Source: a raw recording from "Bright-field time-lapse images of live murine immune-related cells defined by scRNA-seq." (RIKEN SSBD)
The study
The depositors filmed single live mouse cells in bright field, isolated them with an automated cell picker and profiled them by single-cell RNA sequencing, which gave each cell its type. One set covers three cell lines; the other, which includes this file, covers primary peripheral blood mononuclear cells (CD4+ T, CD8+ T and B cells).

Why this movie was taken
It is one of many recordings in a collection pairing live images with sequencing-defined types; it was not chosen for any event and may be uneventful. It shows one primary CD8+ T cell; any other cell in view is of unknown type. Greyscale transmitted light, Nikon Ti2-E, 20x objective, one focal plane; brightness is optical contrast and depends on focus, with no reporter. 30 frames, 1 min apart, 0 to 29 min. The field is a 32 x 32 µm crop, enlarged 4x (bicubic) to 0.08 µm per pixel, with fixed contrast and no frames dropped or averaged. The crop appears re-centred on the cell (inferred), so travel cannot be read and neighbours or debris may shift. No treatment is recorded; medium, temperature and substrate are unknown.

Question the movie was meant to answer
What do the shape, outline and internal texture of this cell look like over 29 min, and do they change?

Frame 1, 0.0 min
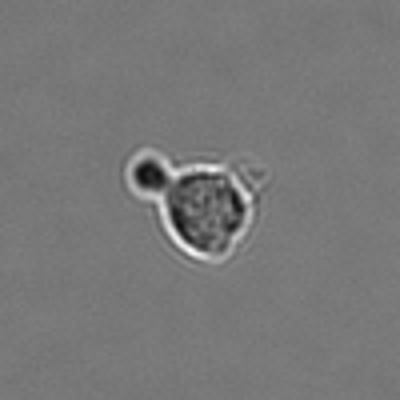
The cell is a primary mouse CD8+ T cell, a lymphocyte whose nucleus normally fills most of the cell and leaves only a thin rim of cytoplasm beneath an actin-supported membrane. In other work, resting T cells in suspension stay nearly round. When they polarise or migrate, branched actin pushes out a leading edge and the contractile rear forms a uropod, reshaping the cell within minutes [PMC4649030]. One frame per minute can follow such remodelling, but not faster ruffling or brief blebs.

Here the cell is about 7 µm across, which fits a small, unenlarged lymphocyte. It is not quite round: its body tapers to a blunt lobe beside a shallow notch, so its cortex is probably under uneven tension or mildly active. Its interior is mottled, probably by chromatin and organelles, though one focal plane cannot separate them.

A smooth, compact body of about 3 µm sits against the cell opposite the notched flank. It could be a bleb or uropod-like knob of this cell, or an attached platelet, apoptotic fragment or other particle. A bleb should grow or retract, whereas a passenger should keep its size. On another flank the rim is interrupted and a faint structure about 2 µm across lies against it, either a thin, out-of-focus membrane sheet or a particle. The shape alone does not show whether the cell is activated, resting or stressed.

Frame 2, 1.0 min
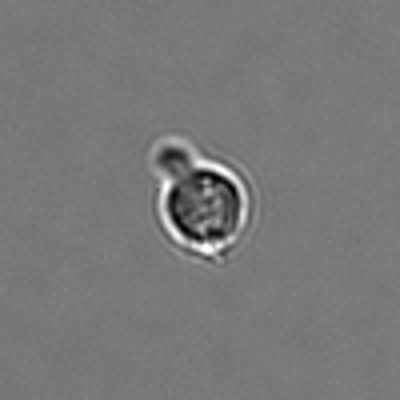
The T cell has either pulled in its blunt lobe or turned that side out of view, and its body is now close to round at much the same width. If the lobe was withdrawn, cortical actomyosin probably tightened around it, which lymphocytes can do within a minute. A short, pointed tip remains near the lobe's former position. It could be a retraction remnant or a new, small protrusion. The faint structure at the other flank is gone.

The cell also travels: against the fixed texture of the dish it has moved about 8 µm, roughly one cell diameter, and the attached body lies on the trailing side. Rolling that far without slipping would have turned the cell by well over 90°, yet the attached body has shifted only about 20° around the rim, so the cell has probably pivoted slightly rather than rolled. The attached body looks paler and blurred, as if tilted out of the focal plane, and the interior shows a different pattern of bright granules. The body stays joined through this journey, so it is more than a chance neighbour. However, its altered outline does not yet separate a bleb or uropod from a firmly stuck particle, because defocus could produce the same change.

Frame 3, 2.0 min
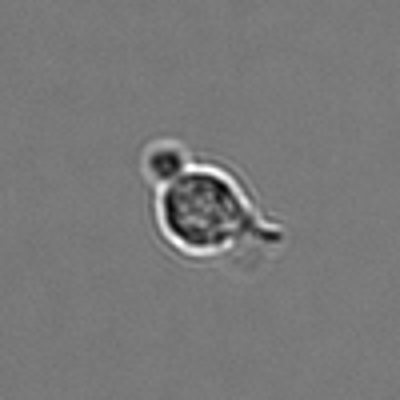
The T cell is breaking its round symmetry. Its body now tapers on one flank into a narrow process about 3 µm long. Rolling alone would not easily turn a round body into a teardrop, so the cortex is probably remodelling. The process stands more than 45° around the rim from the short tip of a minute ago, while the attached body has hardly shifted, so it looks like a new protrusion rather than growth of that tip. Extension of a few micrometres in a minute fits actin-driven growth, although a tether pulled from an adhesion is also possible.

The sharp rim is interrupted at the base of the process, and a faint veil lies beside it. This could be a thin lamella partly out of focus, with the process as its fold or edge. The cell has moved another 8 µm or so across the dish, and the veil faces the direction of travel, so this is probably its leading side.

The attached body trails, compact and round again at about its first size. Its blurring at 1 min was therefore probably tilt or defocus, which slightly favours a stuck particle over a growing bleb, but a stable uropod knob remains possible.

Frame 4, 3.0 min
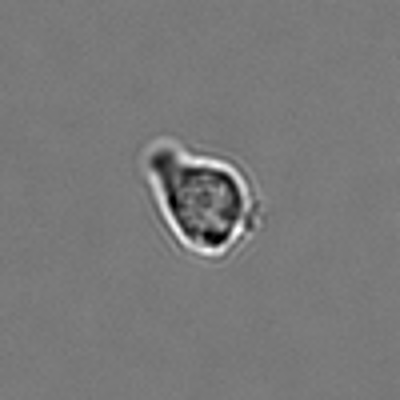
The T cell has withdrawn its process and veil within a minute, leaving only a small, irregular fringe on that flank. The rim there has closed again. Such a quick reversal fits an unstable actin protrusion, perhaps a lamella that failed to hold, better than an established tail, although tilting out of the focal plane could hide part of it.

On the opposite side, the body now tapers into the attached knob. The boundary between them has gone, and a dark band runs from the knob along the cell's flank, as if cytoplasm fills a shared neck. My lean at 2 min toward a stuck particle now looks weaker: a uropod-like extension of the cell is more likely, probably shaped by rear myosin II contraction. The cell could instead be stretching toward a firmly bound particle, or overlapping it.

A dense patch has appeared beneath the membrane away from the knob. It may be displaced organelles or thicker cytoplasm, but refocusing could also create it.

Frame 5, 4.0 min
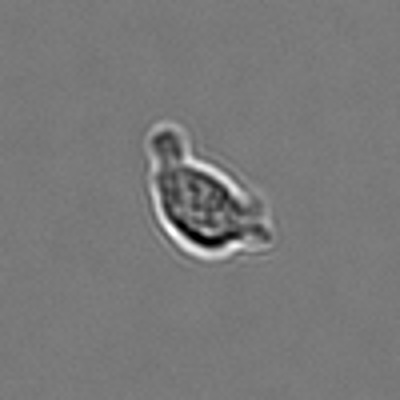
The T cell is elongating along one axis and now looks polarised, stretching to about 12 µm from end to end as its body narrows. On the flank that withdrew at 3 min, it has again pushed out a thin, ragged sheet of 2–3 µm with a denser, finger-like ridge. The rim opens at its base, which fits an actin-driven lamella. Its return to the same side suggests that the protrusive site persisted, so the earlier withdrawal was a pause or partly tilt rather than a failed front.

At the opposite end, the knob has become a longer, blunt stalk with an open neck into the body. This strengthens the uropod reading, probably with myosin II squeezing the rear, although a bound particle at its tip remains possible. Against the fixed texture of the dish, the cell has moved about 9 µm in the last minute with the stalk trailing and the ragged end on its leading side, so front and rear now rest on travel as well as shape. A primary T lymphocyte filmed elsewhere averaged 9.6 µm per minute [PMC4649030], so crawling could account for this, but passive drift is not excluded.

The dense patch has spread into a crescent beneath one flank, perhaps cytoplasm displaced around the nucleus, or edge shading from a tilted body.

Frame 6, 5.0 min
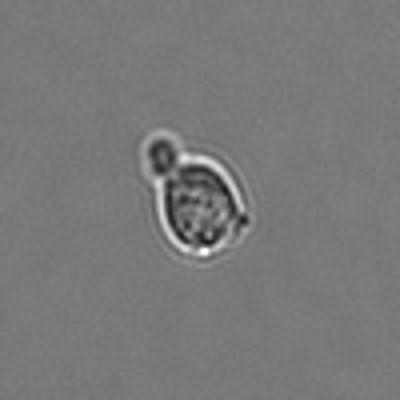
The T cell has pulled its sheet back again and shortened from about 12 to 10 µm end to end, its body filling out into a broad oval. Only a dark nub and a thin fringe of about 1 µm remain on the protrusive flank. That flank has now extended and withdrawn twice, which fits actin protrusions that form but fail to hold, perhaps because adhesion is weak or cortical tension is pulling them in. Sampling each minute could miss faster cycles, and tilt may exaggerate the change.

At the other end, the stalk has become a compact, ring-edged knob again, about 2–3 µm long, with a narrow, faint junction to the body. The elongated shape at 4 min was therefore transient, but front and rear were not exchanged: the cell moved nearly 12 µm in this minute with the knob still trailing. A uropod whose neck has pinched explains this well. This single shape does not exclude a bound particle, but other CD8+ T cells in the same collection carry a similar dark, ringed knob on a tapering neck.

The dark crescent has gone while granules show throughout the interior, so it was probably a product of cell shape or tilt rather than a stable compartment.

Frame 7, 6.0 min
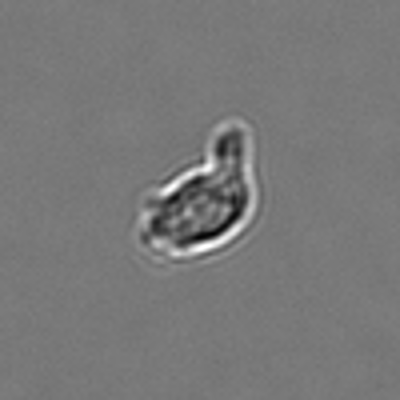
The T cell has changed course and polarised again. Its path across the dish turned by about 60° in this minute, its stalk swung by the same amount so that it still trails, and a new ragged fringe formed on the flank that now leads. The fringe shifted about twice as far around the cell as the stalk, so whole-cell turning alone is not enough: the cell has bent and built its fringe at a new site. Weak actin protrusion there may have steered the turn, or the cell may have been deflected and repolarised to match.

The body has narrowed from a broad oval to about 5–6 µm and the cell stretches to roughly 11–12 µm from end to end. The knob has again become a blunt stalk, about 3–4 µm long, with one flank running smoothly into the body's rim and mottled texture filling a wide neck. This repeats the shape at 4 min and favours a uropod-like extension whose neck opens and pinches, probably through myosin II contraction, though a particle could still cap its tip.

A dark crescent returns beneath the convex flank, again as the body elongates, supporting an effect of cell shape rather than a lasting compartment.

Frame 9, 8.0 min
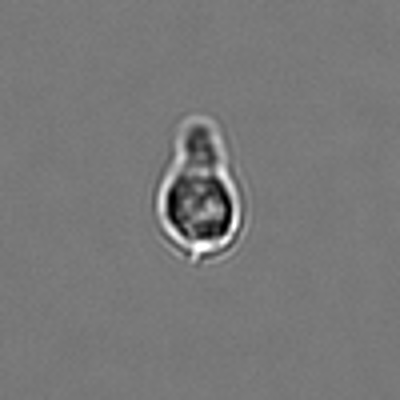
The T cell has completed a third cycle of protrusion and withdrawal at the end opposite the stalk. By 7 min, the ragged fringe had broadened into a thin, low-contrast sheet of 2–3 µm with an open rim, as expected of an actin-driven lamella. By 8 min the sheet has gone, leaving a closed rim and one spike about 1 µm long, probably a retraction fibre or the sheet's folded remnant. Protrusion keeps returning to this end, which leads as the cell moves across the dish, so the polarity probably persists even though each sheet is short-lived.

The stalk stayed about 3 µm wide without a constriction while the sheet was out, and then became a tapering neck about 4 µm long, with both flanks continuous with the body. This makes a uropod-like extension clearly more likely than a stuck particle. The bend has straightened, and the main body is compact and round, perhaps with the nucleus filling it and mostly cytoplasm in the neck. Dark shading now lines both flanks, again following body shape.

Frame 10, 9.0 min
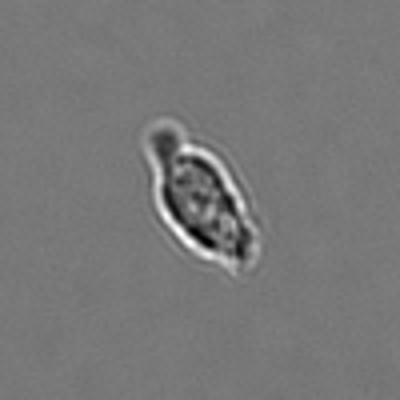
The T cell has polarised a fourth time, reaching about 13–14 µm from end to end, its longest so far. Its body has hardly narrowed, staying between 5.5 and 6 µm wide, but has lengthened from about 6 to 8–9 µm. The end that had closed at 8 min has reopened, but now as a blunt, tapering lobe with dark, granular contents and a weak rim, flanked by a short point. Cytoplasm and organelles have probably followed the actin-driven edge forward, giving a fuller front than the earlier thin sheets. The cell also covered about 12 µm in this minute, its longest step so far, with the lobe in front.

At the rear, the broad neck has narrowed and shifted to one flank. A strip of cytoplasm still joins the stalk to the body along that side, supporting a uropod-like extension, while a sharp shoulder notches the other. The stalk has lost its mottling, so myosin II may have squeezed its contents into the lengthening body, although its blurred tip suggests it has also tilted out of focus. Whether the nucleus lengthens with the body is not resolved.

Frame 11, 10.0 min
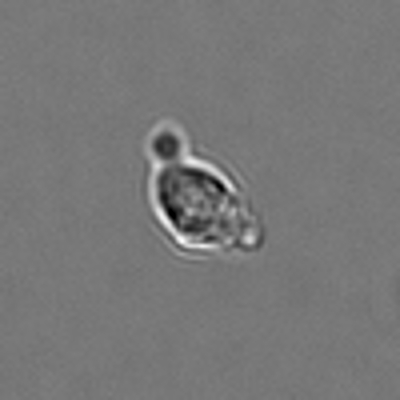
The T cell has shortened from about 13–14 to 12 µm end to end at an almost unchanged body width of 5.5–6 µm, and it has kept its front. The blunt lobe of 9 min has become a broader, granular cap about 3 µm long with a weak, open rim. Earlier protrusions mostly vanished within a minute; this one persists while changing shape, perhaps because cytoplasm now fills it and actin supports its edge. A bright, dark-edged spot of about 1 µm sits at its tip, possibly a small bleb, vesicle or thickened ruffle.

At the rear, the strip of cytoplasm along one flank has given way to a round, ring-edged knob on a constricted neck. Myosin II could have pinched it again, although this shape alone also fits a stuck particle. The knob is dark with a bright ring while the tip spot is the reverse, so the two ends probably lie at different heights, and tilt may account for some of the shortening.

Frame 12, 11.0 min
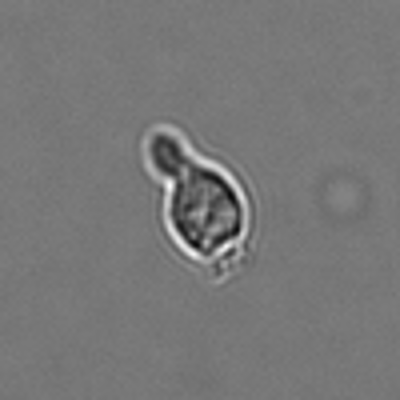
The T cell has pulled the cytoplasm out of its front, so the fuller lobe of 9–10 min lasted only a minute or two longer than the earlier sheets. A sharp, nearly straight rim now closes the body where the granular cap opened, leaving a thin, ragged fringe of about 2 µm with dark specks. The bright tip spot has gone too. Cortical actomyosin has probably tightened across the base, stranding folded membrane or weak actin ruffles beyond it.

At the rear, the round knob has stretched into an oval stalk about 3–4 µm long. One flank runs smoothly into the body, and only a faint, pale seam marks the other side of the neck. A rigid particle should not elongate like this, so a uropod-like extension gains support, although tilt could contribute.

The stalk also filled as the front emptied at 7–8 min, which may reflect cytoplasm being squeezed rearward. At 4–5 min, however, both ends extended and shortened together, so the coupling is not fixed.

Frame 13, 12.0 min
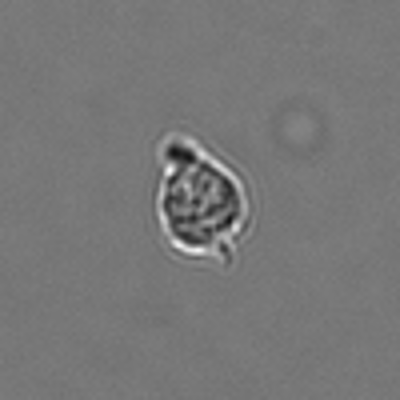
The T cell is drawing in its rear and rounding up, shortening its body and stalk from roughly 12 to 9–10 µm. The oval stalk of 11 min has shrunk to a low, dark cap under 2 µm long. Its outer flank runs straight into the body and only a shallow notch marks the other side. A rigid particle could not merge like this, so retraction of a uropod-like extension fits best, with its cytoplasm probably returning to the body. A stalk tilted toward the viewer could also look short and dark, so some length may be hidden.

At the front, the ragged fringe has gathered into one narrow process about 2 µm long, and the rim has reopened at its base. It may be folded membrane from the collapsed sheet or a new actin protrusion. As both ends shortened together, a simple exchange of cytoplasm between them now looks less likely. Granular texture fills the rounder body as the dark side shading thins, again following shape.

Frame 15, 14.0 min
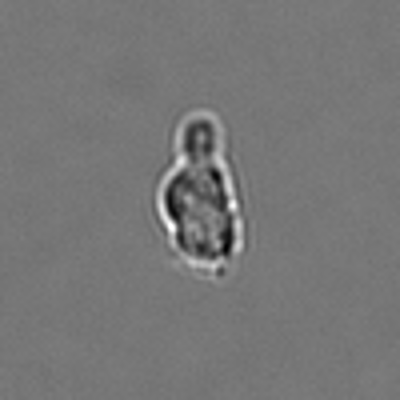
The T cell has reshaped its whole body, first bending into a crescent and then stretching to about 13 µm. At 13 min its rear cap had swelled into a broad lobe, with granular contents running into the body without a seam. By 14 min this had become a parallel-sided stalk about 4 µm long with an open neck. A bound particle could not do this, so I now treat the stalk as part of the cell, probably a uropod-like extension reshaped by myosin II. The 12 min rounding was only a brief pause.

At 13 min the opposite end had two separate projections, a dark nub and a ragged fringe, flanking an inward-curved edge. Two actin-rich sites may have competed briefly, before the end narrowed to a blunt lobe with one speck and a faint fringe.

The body now steps inward by about 1 µm along one flank while the other flank runs straight on, so it is offset rather than pinched, and its width falls only from 5.8 to about 5.3 µm. Uneven cortical tension or the bend straightening out could produce this; the nuclear edge is not resolved.

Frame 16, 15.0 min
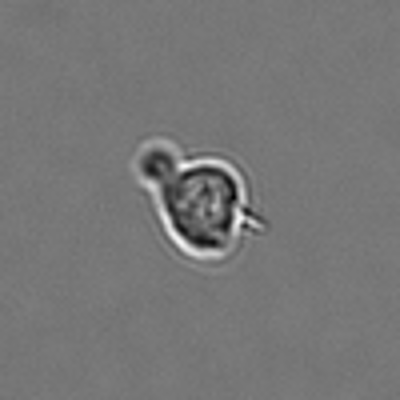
The T cell is shortening and rounding again, from about 13 to 11 µm end to end, while its body widens from under 6 to 7 µm. The stepped flank of 14 min has smoothed out, so that offset was brief, as expected of passing unevenness in cortical tension.

The rear stalk has drawn back into a knob about 3 µm across, joined to the body by a dark neck along one flank. Its contents have probably partly returned to the body, although its blurred outline suggests that tilt hides some length.

The front has lost its fringe. One straight process, about 2 µm long, now projects near where the speck sat, allowing for the cell's turn. It could be a collapsed, folded sheet, a retraction fibre or a new actin-rich spike.

Dark shading now lines most of this rounder body, so it does not simply follow elongation as I had suggested; cell height or focus probably contributes.

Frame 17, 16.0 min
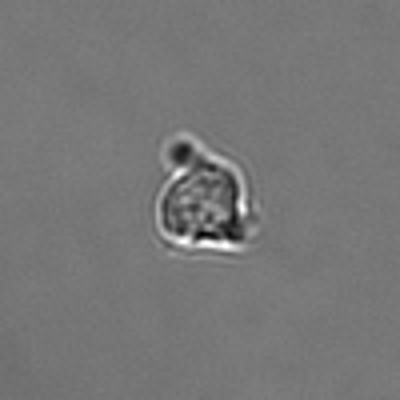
The T cell has opened a new front beside the site of its straight process, which vanished within the minute. The flank now comes to a corner filled with dark, granular contents, where the rim is interrupted and only a faint fringe of about 1 µm lies beyond. Cytoplasm has probably pushed in behind a weak actin edge, as at 9–10 min. The process may have been absorbed into this lobe or retracted. A nearly straight edge about 5 µm long leads to the corner, suggesting cortex pulled taut by the protrusion or an edge held by adhesion.

At the rear, the knob remains rounded, but its dark core is smaller and its neck now runs into the opposite flank from the one at 15 min. The stalk has probably swung on its base, although the cell rolling about its long axis would also switch the sides. The persistent connection again supports a cell extension. Overall length stays near 11 µm, so rounding has paused.

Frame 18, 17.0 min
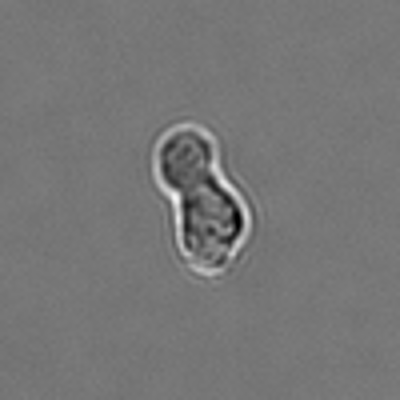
The T cell has shifted much of its volume into the rear and is now a two-lobed hourglass about 12 µm long. In one minute the knob has grown from about 3 to 5 µm across and filled with mottled contents, while the main body has narrowed from about 7 to under 6 µm. The neck is open, about 4 µm wide, with both flanks continuous. Contraction of the body cortex probably drove cytoplasm, and perhaps part of the nucleus, through it, inflating the lobe much like a bleb. Tilting into focus could exaggerate the swelling but hardly explains the thinner body as well.

The angular front, its fringe and the taut edge have gone, leaving a blunt, granular cap inside a thin, closed rim. The rear filled as the front withdrew, so I dismissed cytoplasmic exchange too readily at 12 min. Despite its size, the swollen lobe still trails: the cell moved about 8–9 µm along its long axis with the smaller cap in front, so polarity of travel has not reversed. The waist resembles a division furrow, but the stalk's repeated reshaping makes a contractile neck more likely.

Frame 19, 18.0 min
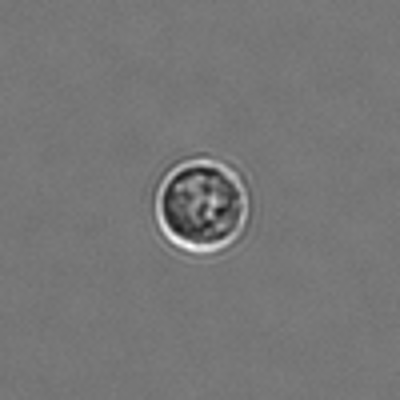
The T cell has lost its two-lobed shape and become an almost perfect sphere about 7 µm across, with a closed rim and no lobe, neck or fringe. The swollen lobe did not become a new front. Cortical tension has probably evened out around the whole cell, merging both lobes through their open neck as protrusion stopped, perhaps with loss of adhesion. Treated as rounded bodies, the two lobes would roughly fill a sphere of this size, so no loss of volume is needed.

The cell could instead have tipped onto its end, hiding one lobe above or below the focal plane. However, it is now wider than the roughly 6 µm body at 17 min, which favours true rounding. A swap with another cell is very unlikely: against the dish texture the tracked position moved about 9 µm, an ordinary step in about the usual direction, and no second cell is in view before or after. The absence of a second daughter and the merging of the lobes argue against division. Coarse granules now lie throughout the interior, probably remixed organelles and chromatin, while the dark lining again follows height or focus.

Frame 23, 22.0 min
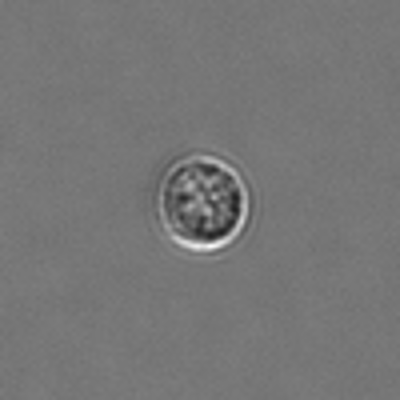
The T cell has stayed round for four minutes, its longest pause so far and a clear break from reshaping almost every minute. Its diameter holds at about 7 µm and no stalk, lobe or sheet returns, so cortical tension is probably even, with the actin-rich front and contractile rear switched off or too weak to deform it. Steady size and the absence of blebs give no sign of swelling, shrinkage or apoptosis.

The pause is in shape, not in travel. The sphere still covers about 10 µm per minute on nearly the same heading as before. Crawling T cells elsewhere slow down when they round up [PMC4649030], and B cells in the same collection, one of them from this plate, drift across the dish toward the same side. Passive transport along the bottom is therefore likely now, and may have carried part of the earlier travel too. Rolling that far without slipping would turn the cell nearly half a turn each minute, enough to explain why the granules rearrange in every frame, though organelle movement and focus may add to it.

The cortex may not be fully quiet: at 21 min a short stretch of rim flattened beside a small break, but by 22 min it had nearly smoothed over, perhaps a failed protrusion. A cell tipped on end would have to keep its changing lobes hidden throughout, so true rounding gains support.

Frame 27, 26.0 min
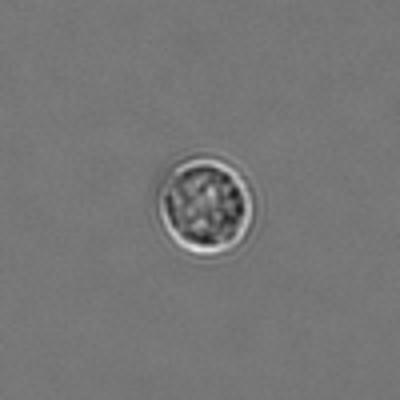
The T cell remains round, now for eight minutes, so whatever holds its cortical tension even is stable, and the polarised front and rear have not reformed. Its diameter stays at about 7 µm, giving no sign of swelling or shrinkage. It still crosses the dish without interruption, from about 5 µm in the slowest minute to 15 µm in the fastest, the longest step yet. A featureless sphere is unlikely to crawl faster than the polarised cell did, which supports drift or rolling.

The surface is not wholly inert. At 24 min a small, dark-centred bulge stood 1–1.5 µm beyond the rim, and it was gone a minute later. The bright rim continued beneath it, unlike the open rims of the earlier sheets, so a brief bleb or an overlying ruffle is likelier than a new front. The dish was clear at that spot both before and after, so it was not a fixed particle, though one carried along with the cell would look similar. At 25 min the rim on the opposite flank was faint around a dark speck, but it had nearly closed by 26 min. If these were cell protrusions, the cortex can still give way locally but cannot sustain polarity. A single possible bleb does not suggest apoptosis.

The granules still rearrange each minute, as rolling would produce, with organelle movement and focus unseparated from it.

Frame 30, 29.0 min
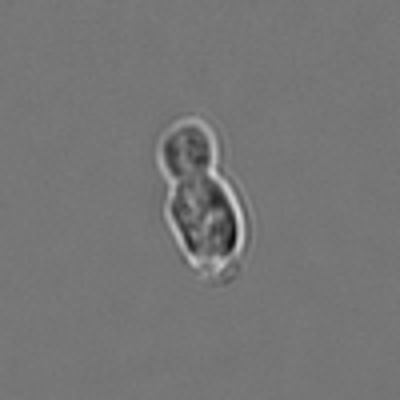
The T cell has broken out of its ten-minute rounding and repolarised, so its shape-changing machinery was paused rather than lost. At 27 min its rim had small breaks beside dark specks. By 28 min one flank, on the side facing travel, had opened into a corner with a veil of about 1 µm, probably a new actin-rich front. Within the next minute the cell stretched from about 7 to 12–13 µm, with a ragged fringe on roughly that side and a mottled lobe 4–5 µm across opposite.

Both flanks run into the lobe through an open neck. Body contraction probably drove cytoplasm, and perhaps part of the nucleus, into it, much as at 17 min. The body has narrowed to about 5 µm, which favours true reshaping over a tipped cell, and the two lobes roughly account for the sphere's volume.

The path across the dish is unbroken through rounding and recovery, so this is the same cell. Its last step, about 12 µm, runs along the new long axis with the fringe leading and the lobe trailing, the arrangement it had before rounding. Whether polarity survived as a hidden bias or was rebuilt, perhaps cued by the direction in which the cell was moving, is unresolved.

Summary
This CD8+ T cell repeatedly switched between a polarised and a rounded state while travelling across the dish. In other work, actin pushes out a T cell's front while the uropod contracts at its rear [PMC4649030]; both are inferred here from shape and travel, with no reporter. From 0 to 17 min the cell reshaped almost every minute, between about 9 and 14 µm end to end. Thin sheets and fuller lobes formed on its leading side and usually withdrew within one or two minutes. A trailing stalk or knob stretched, pinched and merged with the body, so by 14 min it was best read as a uropod-like part of the cell. When the path turned by about 60° at 6 min, the stalk and the protrusive end turned with it. At 17 min the stalk swelled into a 5 µm lobe, giving an hourglass. By 18 min the cell was a sphere about 7 µm across, and it stayed nearly round until 28 min, when a corner and veil opened. By 29 min the hourglass had returned, so rounding was reversible. Against the fixed texture of the dish, the cell moved about 9 µm per minute before rounding and 10 µm per minute while round, some 270 µm in a nearly straight line.

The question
The movie answers the question clearly for shape and outline, and partly for texture. The cell changes greatly: a round body with a knob (0 and 5 min), a stalk opposite a ragged fringe (11 min), an angular lobe with a taut edge (16 min), a smooth sphere (18–26 min) and a two-lobed hourglass (17 and 29 min). The rim is sharp and nearly continuous around the sphere, apart from brief local breaks, but often opens at protrusions. The interior stays mottled and its granules rearrange each minute, but one focal plane cannot separate organelle movement from rolling or refocusing. The unbroken path, with no other cell close by, makes a switch to another cell during rounding very unlikely. Nuclear shape, activation state and the force behind the travel remain unanswered.

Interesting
First, the cell paused as a sphere for about ten minutes, then repolarised, yet kept moving at the same pace. Crawling T cells usually slow when they round up [PMC4649030], and other cells of the collection, including B cells, move toward the same side, so drift or rolling along the bottom probably carries at least the sphere. I am sure of the rounding and the travel, fairly sure that passive transport contributes, and unsure why the cell rounded. Beads or fixed cells filmed in the same well would measure the drift; interference reflection imaging with actin and myosin reporters would test adhesion and tension.

Second, a swollen trailing lobe formed twice, at 17 and 29 min, as the body narrowed. Contraction may drive cytoplasm, and perhaps part of the nucleus, through the neck; in migrating T cells myosin IIA helps to move the nucleus through tight gaps [PMC3777879]. I am confident of the shape but not of nuclear entry. A DNA dye with three-dimensional imaging, with and without the myosin inhibitor blebbistatin, would test this.

Third, protrusions repeatedly formed on the leading side but rarely lasted, while the long axis followed the direction of travel to within about 10° on average. Polarity may outlive each front and steer the cell, or movement may orient the polarity. I am sure of the alignment but not of which leads. Filming every few seconds on ICAM-1 versus a non-adhesive surface, with a uropod marker and no flow, would test this.

